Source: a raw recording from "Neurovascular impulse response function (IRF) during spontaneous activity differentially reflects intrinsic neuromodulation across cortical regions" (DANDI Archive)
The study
The authors use widefield imaging of dorsal cortex in awake, head-fixed mice to ask whether the coupling between spontaneous neuronal activity and haemodynamics depends on neuromodulation. Pupil, whisking and body movement track arousal.

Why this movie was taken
It is one of many resting-state recordings, not chosen for what it shows, and may be uneventful. Female Thy1-jRGECO1a mouse Thy1_288, windows over both hemispheres, anterior up (possibly rotated or mirrored), no stimulus. Left: population neuronal calcium (jRGECO1a, -6 to +10% dF/F). Middle: norepinephrine (GRAB-NE, ±3.6% dF/F). Right: total haemoglobin (-2.3 to +3.6 uM; dilating vessels brighten). Same field in each; brighter is above that pixel's clip median, darker below; outside exposed cortex is black. 54 s, 181 frames, 0.3 s apart; in the middle and right panels every other frame is interpolated. Smoothed; single cells are not resolved. Fluorescence was corrected for haemoglobin absorption, but vessel artefacts can remain; no motion or bleaching correction was added. No spatial scale. Measured separately: pupil 18-26% of eye diameter until about 42 s, then 31-38%; body movement highest at about 38-48 s.

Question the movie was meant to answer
How do calcium, norepinephrine and blood volume vary over the cortex during spontaneous activity, and how do they relate to each other and to arousal?

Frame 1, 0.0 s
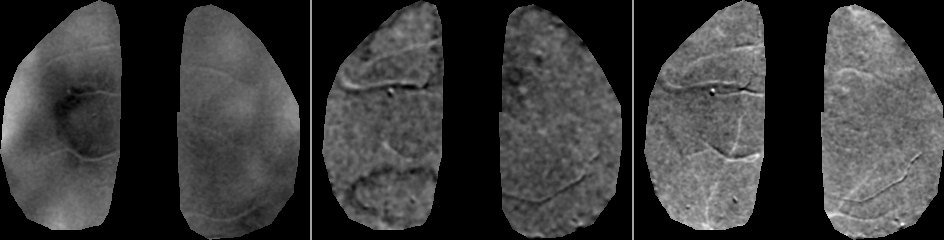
The dorsal cortex of an awake mouse is running without a stimulus, and three of its interacting signals are being read at once. Thy1-driven jRGECO1a reports summed calcium in excitatory neurons, including their processes; GRAB-NE reports norepinephrine released by locus coeruleus axons, which branch widely through cortex; total haemoglobin follows local blood volume. From other work, active neurons and their partner cells relax arteriolar muscle, so blood volume rises a second or so later, whereas norepinephrine can contract vessel muscle and pericytes [PMC12516802] and also changes neuronal excitability. The recording asks how these influences combine as arousal drifts.

At the start the pupil is at its smallest, about 18%, so the animal is probably quietly awake, and norepinephrine fits: GRAB-NE is low across all exposed cortex, about 1.3% below its median. In other mice noradrenergic axons and pupil size rise and fall together [PMC5105162]. Neuronal activity is already uneven: calcium is above its median along the lateral cortex, most strongly on one side, while a medial territory of that same hemisphere sits low, with an especially dark lateral rim. The other hemisphere's medial cortex is only slightly low, which is notable because spontaneous activity is usually bilateral; this could be a local lull or a non-neuronal effect. Blood volume is slightly above median in most regions and shows no broad patch mirroring the calcium pattern. The paired light and dark vessel edges probably reflect slight brain movement rather than dilation.

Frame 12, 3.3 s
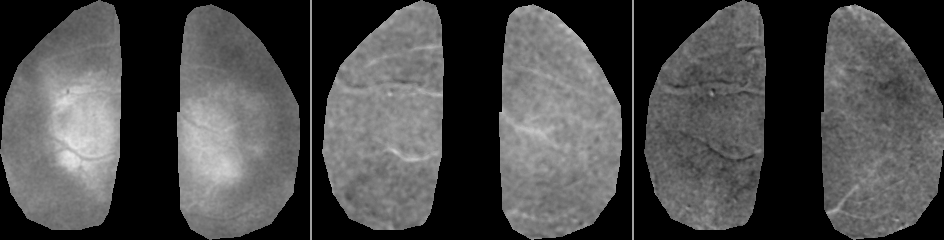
Excitatory neurons in medial, mid-to-posterior cortex have swung from quiet to strongly active, now in both hemispheres. The swing came in pulses: a brief burst along one anterolateral cortex at 0.3 s gave way to a widespread lull near 1.8 s, then matching medial patches rose at 2.1–2.4 s, faded, and returned much stronger at 3.3 s. Callosal connections or shared thalamic drive probably synchronise the two sides. The pupil is still only about 20%, but body movement averages 3.0 mV over 2–4 s, well above its usual 1.2 mV, so a small movement may be driving this medial burst; fidgets are a major source of spontaneous cortical activity in other head-fixed mice [PMC8802326].

The territory low at the start is largely the one now active, with a similar lateral edge, so a local neuronal lull looks likelier than the artefact suggested earlier; the other hemisphere also had a brief trough, placed more laterally. The vessels agree: blood volume in medial cortex sank about 1 uM below its surroundings by 1.2 s, following the opening lull, and that deficit closed by 3.0 s, after the 2.1–2.4 s pulse.

GRAB-NE dips from its already low level to about -2.5% at 1.8 s and then climbs slightly above median by 3.3 s. So abrupt a dip, as blood volume rose, is probably incomplete haemoglobin correction, but the slower climb may be real.

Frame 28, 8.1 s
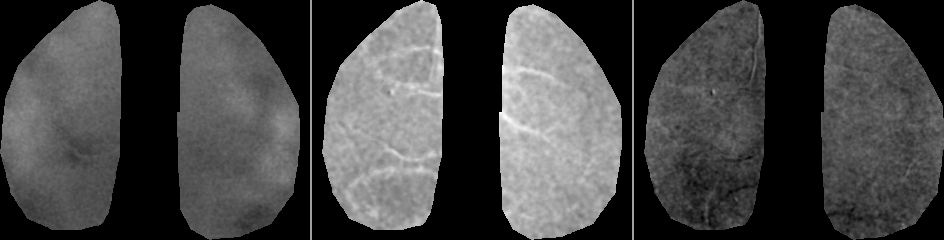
The medial neuronal activation has ended, and the vessels have answered it. Excitatory neurons there fired in two bouts in both hemispheres, peaking at 3.6 s and again from 4.8 to 6.3 s, with calcium back at its median between them at 4.5 s; they quietened by 7.2 s, and activity is now modestly raised along both lateral margins instead. Blood volume rose over the same medial territory, clearest in one hemisphere, where it stood about 1.2 uM above the surrounding cortex at 6.6 s, and faded by 8.1 s. That co-localised rise, lagging and outlasting the calcium by about a second, fits arteriolar dilation driven by local activity. The other hemisphere's relative rise was about 0.5 uM, matching its weaker calcium.

GRAB-NE dropped at 4.2 s and rebounded by 4.8 s across cortex, with blood volume moving oppositely, so brain movement or residual haemoglobin absorption is likelier than release for that flicker. The level it reached is different: GRAB-NE has stayed about 1% above median since 4.8 s while blood volume in most cortex fell, and the pupil grew from 18–20% to about 25%. A real, modest rise of norepinephrine fits that timing. It could also contribute to the low blood volume outside medial cortex by constricting vessels, although bright vessel traces in GRAB-NE show that some absorption remains.

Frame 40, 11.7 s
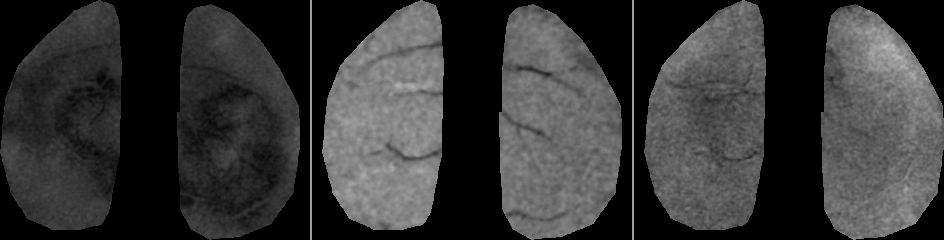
Excitatory neurons have moved from patchy lateral activity into a lull spanning both hemispheres. Calcium flickered along the lateral margins until 9.3 s. At 9.9 s it strengthened in lateral and anterolateral cortex while one medial territory fell. By 10.5 s only small foci stayed active beside quiet zones, and by 11.7 s activity was low almost everywhere, lowest in mid-medial cortex on both sides. The decline began while blood volume was still minimal, so haemoglobin absorption is unlikely to explain it; synchronised withdrawal of excitatory drive is more probable, and body movement was also low by 10–12 s.

Blood volume bottomed at 10.2–10.8 s, deepest in the medial territory that had dilated earlier, then rose by 11.7 s, most along one anterolateral margin. That follows the lateral activity there by 1–2 s, fitting dilation that outlasts its neuronal trigger.

GRAB-NE fell substantially, from about 1.5% above median at 9.0 s to slightly below it at 11.7 s. Most of that fall came while blood volume was also falling, the opposite of what absorption would produce, so the norepinephrine rise has probably subsided. Its vessels did turn from bright to dark as blood volume recovered after 11 s, so the last part may be incomplete correction.

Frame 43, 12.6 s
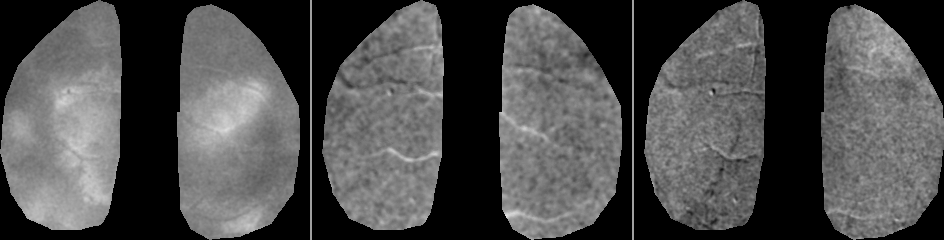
Excitatory neurons have flipped from the lull into a new activation of both hemispheres, following the same lull-then-rebound sequence seen near 1.8–3.3 s. The release was staggered: at 12.0 s lateral cortex was recovering, with an active focus in one anterolateral area, while medial cortex stayed quiet. By 12.3 s calcium had jumped across both medial territories, and by 12.6 s activity reached posteriorly along the midline in one hemisphere and medially from the anterolateral focus in the other. So fast a bilateral switch suggests neurons released together from a shared quiet state, by recurrent, callosal or thalamic drive. Movement is a likely trigger: body movement rises to 3.1 mV in this 2-s period, as it did around the earlier medial burst.

Blood volume rose everywhere to a peak at 12.0 s, before the medial burst, so that broad swing is not its result. The anterolateral rise persists but is fading, and posteromedial cortex in one hemisphere is low; any local dilation from this burst would lag.

GRAB-NE dipped about 0.5% below median at 12.0 s, more in one hemisphere, and was almost back by 12.6 s while its vessels brightened. The dip coincided with the blood-volume peak, so residual absorption explains it at least as well as a fall in norepinephrine.

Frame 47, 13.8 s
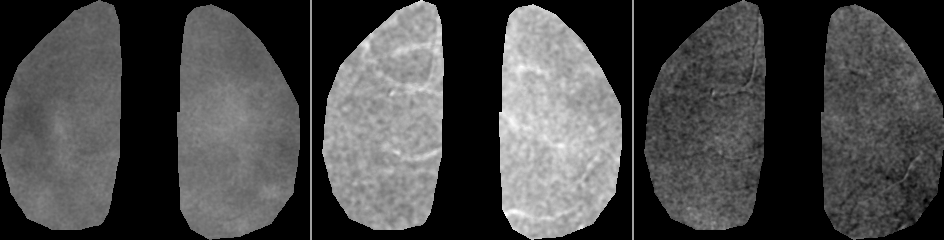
Excitatory neurons ended the medial burst within about 0.6 s, and activity shifted to lateral cortex before fading. By 12.9 s calcium had shrunk to small foci. At 13.2 s medial cortex was back at its median while lateral patches rose in both hemispheres, and at 13.5 s both lateral margins were active, one much more strongly. By 13.8 s calcium was nearly uniform and close to its median. In this burst lateral cortex followed medial cortex; whether the territories inhibit one another is a guess.

Blood volume has fallen across both hemispheres, which hides the local response. Medial cortex had been 0.5–0.6 uM below its surroundings during the lull and reached or slightly exceeded them by 13.2 s, a small relative filling that fits a short burst. GRAB-NE rose broadly at 13.8 s, more in one hemisphere. Real release is possible, but this is a single measured sample, nearly mirrored in blood volume, whereas constriction should lag release. Less haemoglobin absorption, incompletely corrected, or brain movement would link the two at once, and a norepinephrine-insensitive sensor in a control mouse also moves opposite to fast blood-volume swings.

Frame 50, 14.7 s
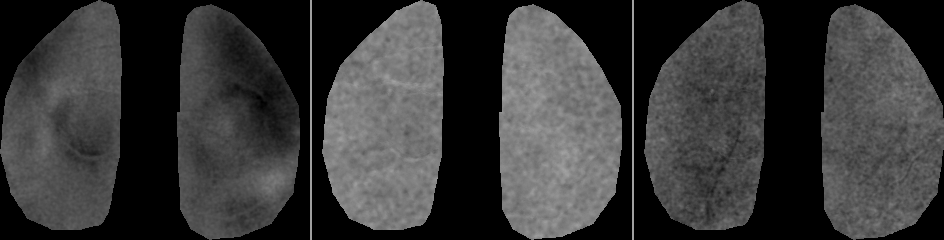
Excitatory neurons have run another lateral pulse, this time followed by a deep local lull in one hemisphere. Lateral cortex began to activate on one side at 14.1 s. By 14.4 s it was strongly active there, with smaller lateral foci in the opposite hemisphere, while a rounded medial territory fell quiet. By 14.7 s most of this had collapsed: the second hemisphere's anterolateral and lateral cortex dropped well below median, sparing a posterolateral patch. Blood volume barely changed there, so a synchronised neuronal lull is likelier than absorption. The unequal sides suggest that shared drive is shaped by local circuit state.

Medial blood volume has now slipped back level with or just below its surroundings, so the slight relative filling around 13.2 s was all that followed the 12.3–12.6 s burst. That is small, but so was the burst, at roughly half the calcium rise of the 4.8–6.3 s bout, and a broad fall in blood volume lay over it.

GRAB-NE fell back toward median by 14.4 s as blood volume partly recovered. So quick a reversal, again mirrored in blood volume, further weakens the norepinephrine-release reading of the 13.8 s rise.

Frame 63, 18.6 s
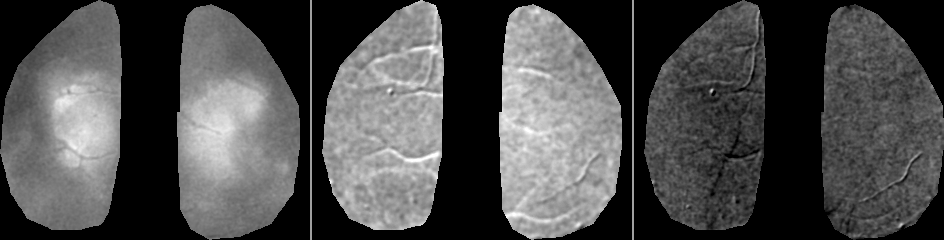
Excitatory neurons in medial cortex of both hemispheres have just fired their strongest shared burst since the 3–6 s episode, after several seconds of weaker activity. The one-sided lull had largely lifted by 15.3 s. Lateral foci then rose on both sides at 15.9 s while medial cortex stayed low, a weak medial pulse followed at 16.5 s, and lateral activity returned at 17.4 s. At 18.0 s both anterolateral margins were active beside a quiet medial cortex, and by 18.6 s the medial territories had switched on together. Medial and lateral cortex sometimes lead in turn, but over the recording so far their calcium mostly rises and falls together, so a shared drive with local differences fits better than strict alternation. Body movement is up again, averaging 2.4 mV over 18–20 s, so this burst too may be movement-linked.

Blood volume is low with no medial rise yet; the earlier lag puts any dilation about a second ahead. GRAB-NE brightened between 18.0 and 18.6 s, but its vessels brightened too. Sharp paired vessel edges at 18.0 s, visible even in the calcium signal, suggest brain movement. A small norepinephrine rise remains possible: the pupil, near 26%, is at its widest so far. Neither effect explains the broad medial calcium rise.

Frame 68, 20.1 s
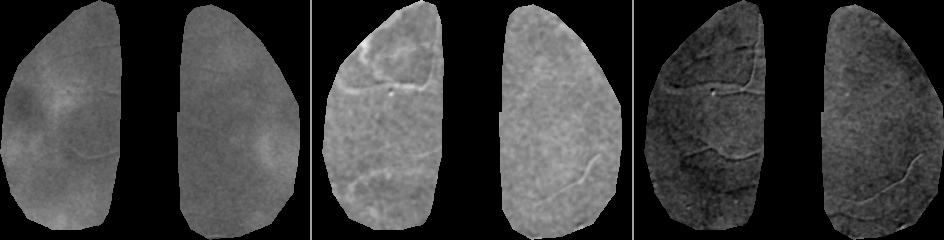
Excitatory neurons are ending the shared medial burst and handing activity outward to lateral cortex, more gradually than after the 12.3–12.6 s burst. Medial calcium dipped at 18.9 s, rose again at 19.2 s in both hemispheres together with lateral cortex, and reached its median by 20.1 s. As it faded, one hemisphere kept a bright arc along the lateral rim of its medial territory until 19.8 s, and by 20.1 s a new lateral focus had appeared in one hemisphere and smaller lateral patches in the other. This order would fit activity spreading through neighbouring circuits as well as shared drive reaching each territory at a different time.

Medial vessels responded, although the response is easy to miss. Blood volume rose everywhere at 19.2 s and then fell, but medial cortex fell less: relative to its surroundings it climbed about 1.0 uM in one hemisphere and 0.6 uM in the other between 18.6 and 19.8 s. A local dilation about 1 s after the burst, riding on a broad fall, explains this; other work likewise separates local from global components of cortical haemodynamics [PMC4922613].

GRAB-NE stayed high at 19.2 s while blood volume rose, then eased back toward median as blood volume fell, so absorption does not explain it and a small norepinephrine transient is plausible, with the pupil near 26%.

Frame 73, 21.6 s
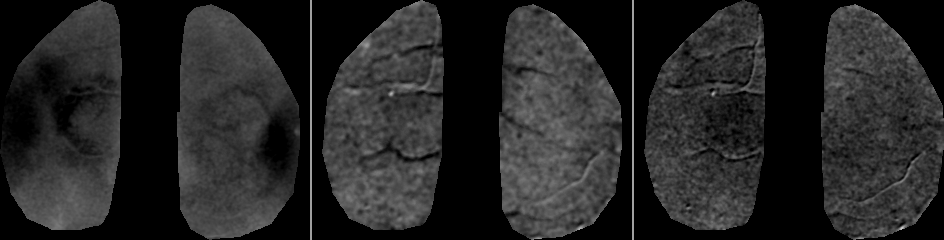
Excitatory neurons in lateral cortex of both hemispheres have fallen into a deep, roughly mirrored lull. By 20.7 s calcium was dropping in both medial territories while posterolateral activity grew on one side. At 21.3 s that activity was strongest, yet a lateral focus in the other hemisphere was already very low. By 21.6 s the first side's lateral cortex had collapsed too, along with the recurring lateral rim of its medial territory. Its sharp outline suggests a boundary between cortical areas. The staggered onset points to locally timed withdrawal of shared drive, and body movement has dropped to about 1.0 mV.

Medial vessels followed their neurons down: medial blood volume stood about 0.4 uM above its surroundings in one hemisphere at 20.4 s, fell below them by 21.0 s, and was 0.6 uM below by 21.6 s. A broad rise at 21.0 s and fall afterwards ran over the whole cortex on top of that.

GRAB-NE slid from near median at 21.0 s to about 1.5% below it at 21.6 s across both hemispheres, while blood volume fell. Rising absorption cannot explain that, so norepinephrine probably declined, in step with a pupil shrinking from about 26% toward 23%; darkening vessels and movement leave its exact size uncertain.

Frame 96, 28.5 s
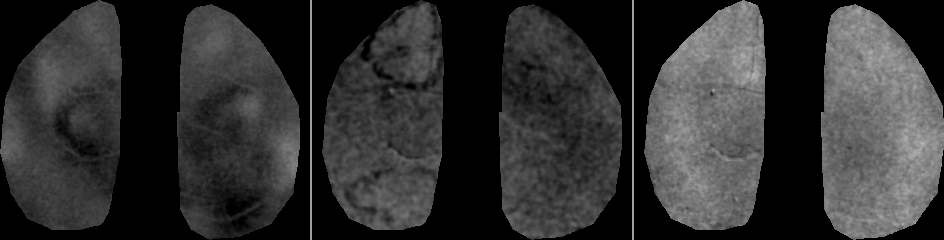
The cortex has settled into a low-arousal stretch: norepinephrine stays low, medial neurons stay mostly below their median, and activity comes in short lateral bursts. Lateral cortex rebounded from its shared lull into a strong bilateral burst at 22.8 s, and calcium was close to uniform by 23.7–24.0 s. A posterolateral focus in one hemisphere then fired at 26.4 s, small mirrored anterolateral foci at 26.7 s, and the same posterolateral area again, brightly, at 27.6 s, with weaker lateral activity opposite. By 28.5 s both lateral margins were modestly active while medial cortex, and posterior cortex on one side, was quiet.

Blood volume over that posterolateral focus climbed about 0.6 uM relative to the whole cortex between 26.7 and 27.6 s, so lateral vessels also answer local activity after about a second. Anterior blood volume ran about 0.5–1.3 uM above median for much of the interval, well outside the bursts, while the quiet medial territory of one hemisphere dropped about 1 uM below median at 25.2–27.0 s.

GRAB-NE never returned to median, staying about 1 to 2% below it since 21.6 s, with the pupil at 20–21% and little body movement. Faster dips mirror blood-volume peaks and are probably residual absorption, but the sustained drop outlasts them. Lower norepinephrine could relax vessels, which fits the raised anterior volume without proving it.

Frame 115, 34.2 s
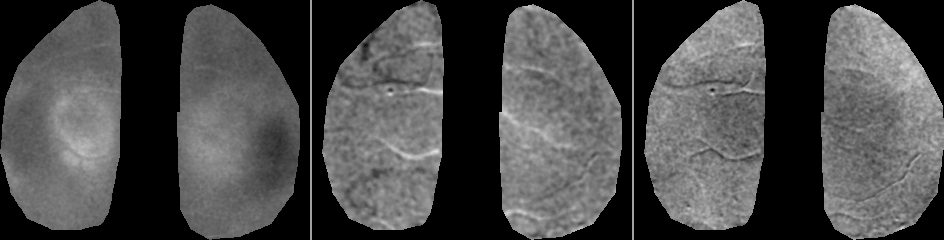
Excitatory neurons in medial cortex of both hemispheres have swung from a long quiet spell into another shared burst, though a weak one, about 2% above median. Posterior cortex flared on both sides at 29.1 s and calcium was nearly uniform at 29.4 s. By 30.3 s medial cortex had fallen well below median while lateral margins were active, and it was still low at 31.2 and 32.4 s, with lateral lulls joining it in places. Recovery was under way by 33.3 s, with a focus at the posterior edge of one medial territory; by 34.2 s both territories were active while one lateral area stayed low. The rim that had fallen furthest led the rebound at 33.9 s, suggesting that neurons there follow shared drive with larger swings.

Blood volume fell medially in both hemispheres from 30.3 s and stayed roughly 0.7–1.1 uM below the surrounding cortex until 33.6 s. This fits arteriolar tone rising as local activity waned. Lower absorption cannot explain the calcium trough, since it would brighten calcium. Any dilation from the new burst should lag.

GRAB-NE remained 1 to 2% below median, and the pupil sat at 18–20%, its smallest since the opening seconds: norepinephrine and arousal are both at a low ebb. GRAB-NE then jumped close to median at 34.2 s with sharp vessel edges; a change that abrupt may be movement, although the pupil bin beginning at 34 s is slightly larger.

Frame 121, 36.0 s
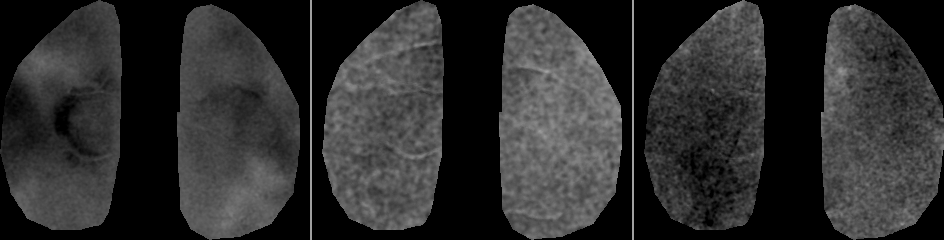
Excitatory neurons have ended the medial burst and handed activity outward again, this time leaving deep quiet in parts of one hemisphere. Medial calcium largely faded within 0.3 s and returned only weakly at 34.8 s. By 35.4 s the rim of one medial territory was falling while anterolateral and posterolateral cortex rose; by 36.0 s that rim and the adjoining lateral margin were deeply quiet, while the other hemisphere had a posterolateral focus. Falling blood volume would brighten calcium, so the quiet is probably neuronal.

Blood volume filled in the medial deficit: relative to its surroundings, medial cortex gained about 1.1 uM in one hemisphere and 0.8 uM in the other between 33.6 and 35.4 s, about a second behind a burst lasting only about half a second. Even weak, brief activity therefore seems able to relax local vessels. Blood volume then dropped across both hemispheres, deepest posteriorly in one. This spread beyond the quiet neurons suggests a broad rise in arteriolar tone.

GRAB-NE dipped sharply at 34.8 s, essentially one measured sample, then recovered to just below median by 35.4 s, its highest sustained approach in over ten seconds, as blood volume began falling. Norepinephrine-driven constriction is possible, but incomplete haemoglobin correction could produce the same opposition, and the pupil is still small.

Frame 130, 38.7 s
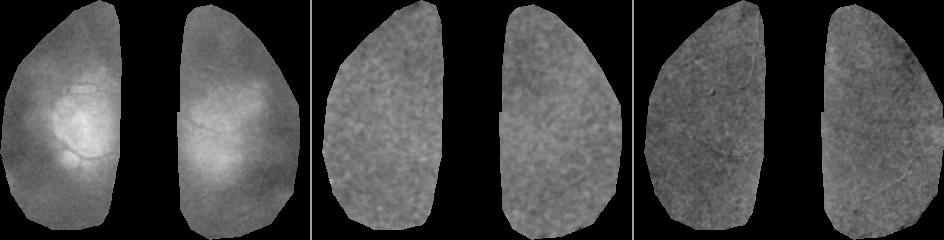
Excitatory neurons have passed from a widespread quiet state into a strong new medial burst in both hemispheres. The quiet became bilateral: by 36.6–36.9 s the second hemisphere developed a medial arc of low calcium resembling the first side's rim, which favours matched cortical areas over a one-sided artefact. Both medial territories then climbed back to about their median at 37.5–37.8 s while lateral cortex stayed low, paused there, and surged at 38.7 s, including the formerly quiet rim. Body movement averages 2.7 mV from 38 s, up from about 1 to 1.7 mV since 20 s. The earlier strong medial bursts also fell in periods of raised movement, so a movement command, or the sensory feedback it produces, is a likely source of this rebound.

Blood volume recovered broadly by 37.2 s except in one medial territory, where the deficit overlaps the quiet neurons and fits locally weaker dilating drive. It then eased elsewhere by 38.4 s; any dilation from this burst should lag.

GRAB-NE fell at 37.2 s with darkened vessels as blood volume rose, then climbed back to median by 38.7 s. The sharp dip again suggests residual absorption. The climb may be the first step out of the long norepinephrine low, but no clear surge accompanies movement onset yet.

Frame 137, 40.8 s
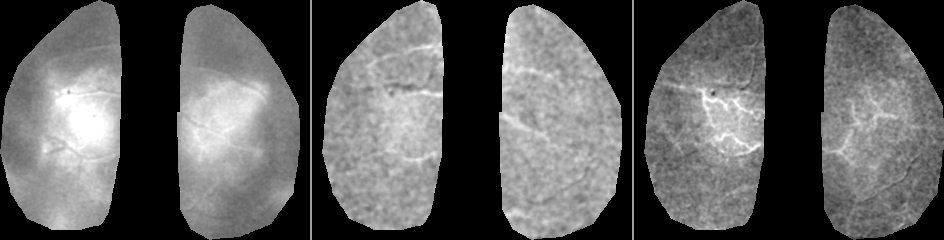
Excitatory neurons have held the medial burst for about 2 s, and the arteries feeding that territory have now clearly dilated. Calcium peaked at 39.0 s, eased by 39.6–39.9 s, then surged again in both hemispheres by 40.8 s, with posterior cortex of one hemisphere joining in while lateral cortex rose much less. Branching vessels, probably pial arteries, began to brighten at about 39.3 s, roughly 0.6 s after the burst took off, and were strong by 40.2 s, just over 1 s behind the calcium peak, with raised blood volume in the tissue between them. The opposite hemisphere responded about half as strongly. Continuous branches staying bright over successive frames fit arterial dilation, probably spreading upstream from active tissue, whereas paired edges on other vessels fit movement.

GRAB-NE dipped at 39.6–40.2 s as blood volume rose, then brightened broadly to about 1.1% above median by 40.8 s, even where medial blood volume remained high. Through both it stayed well above the -1 to -2% of the previous fifteen seconds. Absorption poorly explains that, so norepinephrine release accompanying movement is plausible, and the pupil begins to enlarge in this same period, averaging 26% from 40 s. Anterior and lateral blood volume eased at 40.8 s, perhaps through constriction outside the active territory, although the change is small.

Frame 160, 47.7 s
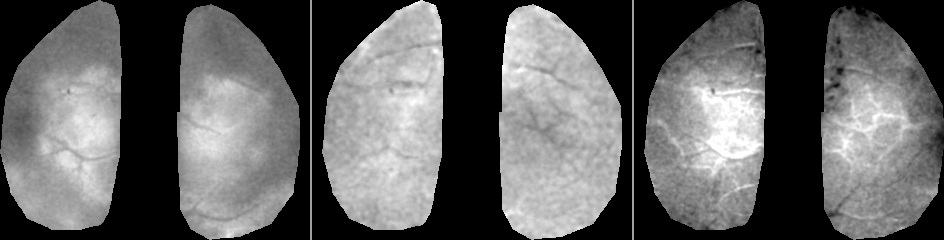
The cortex has entered a sustained aroused state: medial excitatory neurons stay active in both hemispheres instead of falling into medial lulls. Calcium waxes and wanes, with peaks near 41.7, 43.8, 45.9 and 47.4 s and a brief dip at 43.5 s; the 47.4 s peak is the highest of the recording so far, as body movement reaches its maximum. Posterior cortex joins strongly at 41.7, 46.2 and 47.4 s, while anterior and lateral cortex rise only 1–3% above median. Movement commands and sensory feedback probably maintain this drive.

GRAB-NE was near median at 42.6 s, climbed to about 2% above it by 43.8 s and stayed broadly high, peaking near 46.2 s, while the pupil grew from 26% at 40–42 s to 36% by 46–48 s. Part of the first climb coincided with falling blood volume, but the signal remained high when medial blood volume was greatest at 45.0 and 46.8 s, so reduced absorption cannot explain it; locus coeruleus release is likely. The dimmer, vessel-patterned GRAB-NE in one hemisphere at 47.7 s is probably residual absorption over its dilated arteries.

Blood volume dropped across the cortex at 43.8 s, yet medial cortex stayed about 1.4–1.8 uM above its surroundings and reached 2.5 uM above them in one hemisphere by 46.8 s. Local dilating drive apparently outweighs any norepinephrine-driven constriction there, whereas constriction may contribute to low anterior volume.

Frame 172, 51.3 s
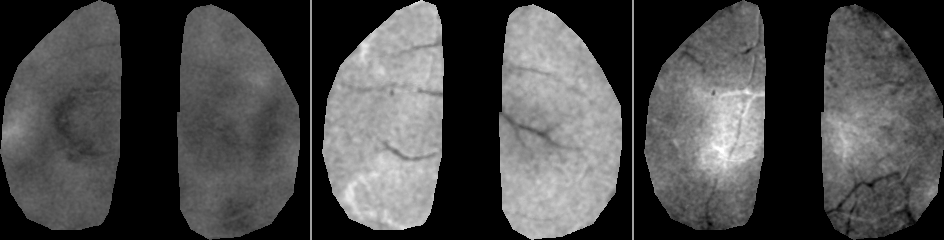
Medial excitatory neurons have left their sustained active state, although norepinephrine signalling still appears high. Calcium stayed raised in both hemispheres past the end of peak movement near 48 s and surged again at 49.5 s, in the period when whisking was strongest. It then fell abruptly between 50.1 and 50.4 s and by 51.3 s was below median in medial cortex, with the familiar lateral rim of one territory lowest. Body movement dropped to 1.6 mV from 50 s, while the pupil was still about 35% and GRAB-NE about 1.3% above median. Medial firing therefore ended with movement rather than with arousal or norepinephrine, so loss of movement-related drive probably contributed, and high norepinephrine alone did not maintain it.

Blood volume began falling before the calcium collapse, outside the medial territories as well as within them. Bright arterial branches in the weaker-responding hemisphere had mostly faded by 50.1 s, and the 49.5 s surge did not restore them, whereas the other medial territory stayed about 2 uM above its surroundings, outlasting its neurons. Continuous dark posterior vessels from 50.1 s suggest constriction, perhaps norepinephrine-driven, though movement is not excluded.

GRAB-NE stayed broadly raised. Its posterior bright arc has no calcium counterpart; the same fixed loop was dark when GRAB-NE was lowest, so it exaggerates the shared signal and probably follows a surface vessel with imperfect correction.

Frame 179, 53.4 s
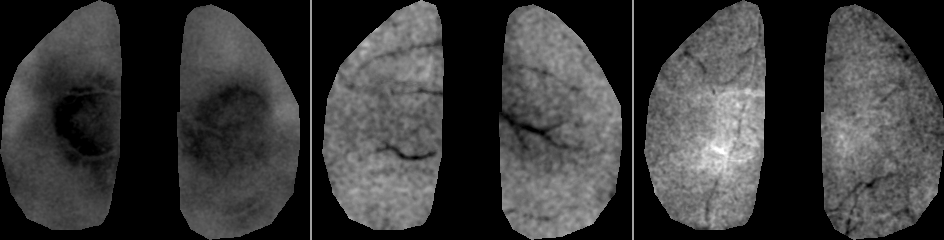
Excitatory neurons in medial cortex of both hemispheres have fallen into one of the recording's deepest shared lulls, about 5 s after peak movement ended. The fall was stepwise: one territory's rim dropped first at 51.6–51.9 s, both sides partly recovered at 52.2 s, then calcium declined progressively from 52.8 s until the quiet reached inside the rim at 53.4 s. Lateral cortex was largely spared. Medial neurons have thus returned to the lulls seen before movement while the pupil is still enlarged.

Medial blood volume contracted to a weaker central patch, from about 1.9 to 1.2 uM above its surroundings, as expected when dilating drive fades. Falling absorption would brighten calcium, so the lull is probably neuronal.

GRAB-NE stayed high until 52.2 s, then fell broadly to slightly below median by 53.4 s. Rising blood volume outside medial cortex may contribute there, but medial blood volume was nearly steady during the fall, and GRAB-NE dropped by about 3% in medial cortex, so absorption cannot account for it and norepinephrine probably declined, as the pupil shrank from 35% toward 31%. Darkening vessels leave its size uncertain. Partial recovery of surrounding blood volume could reflect relief from norepinephrine-driven constriction.

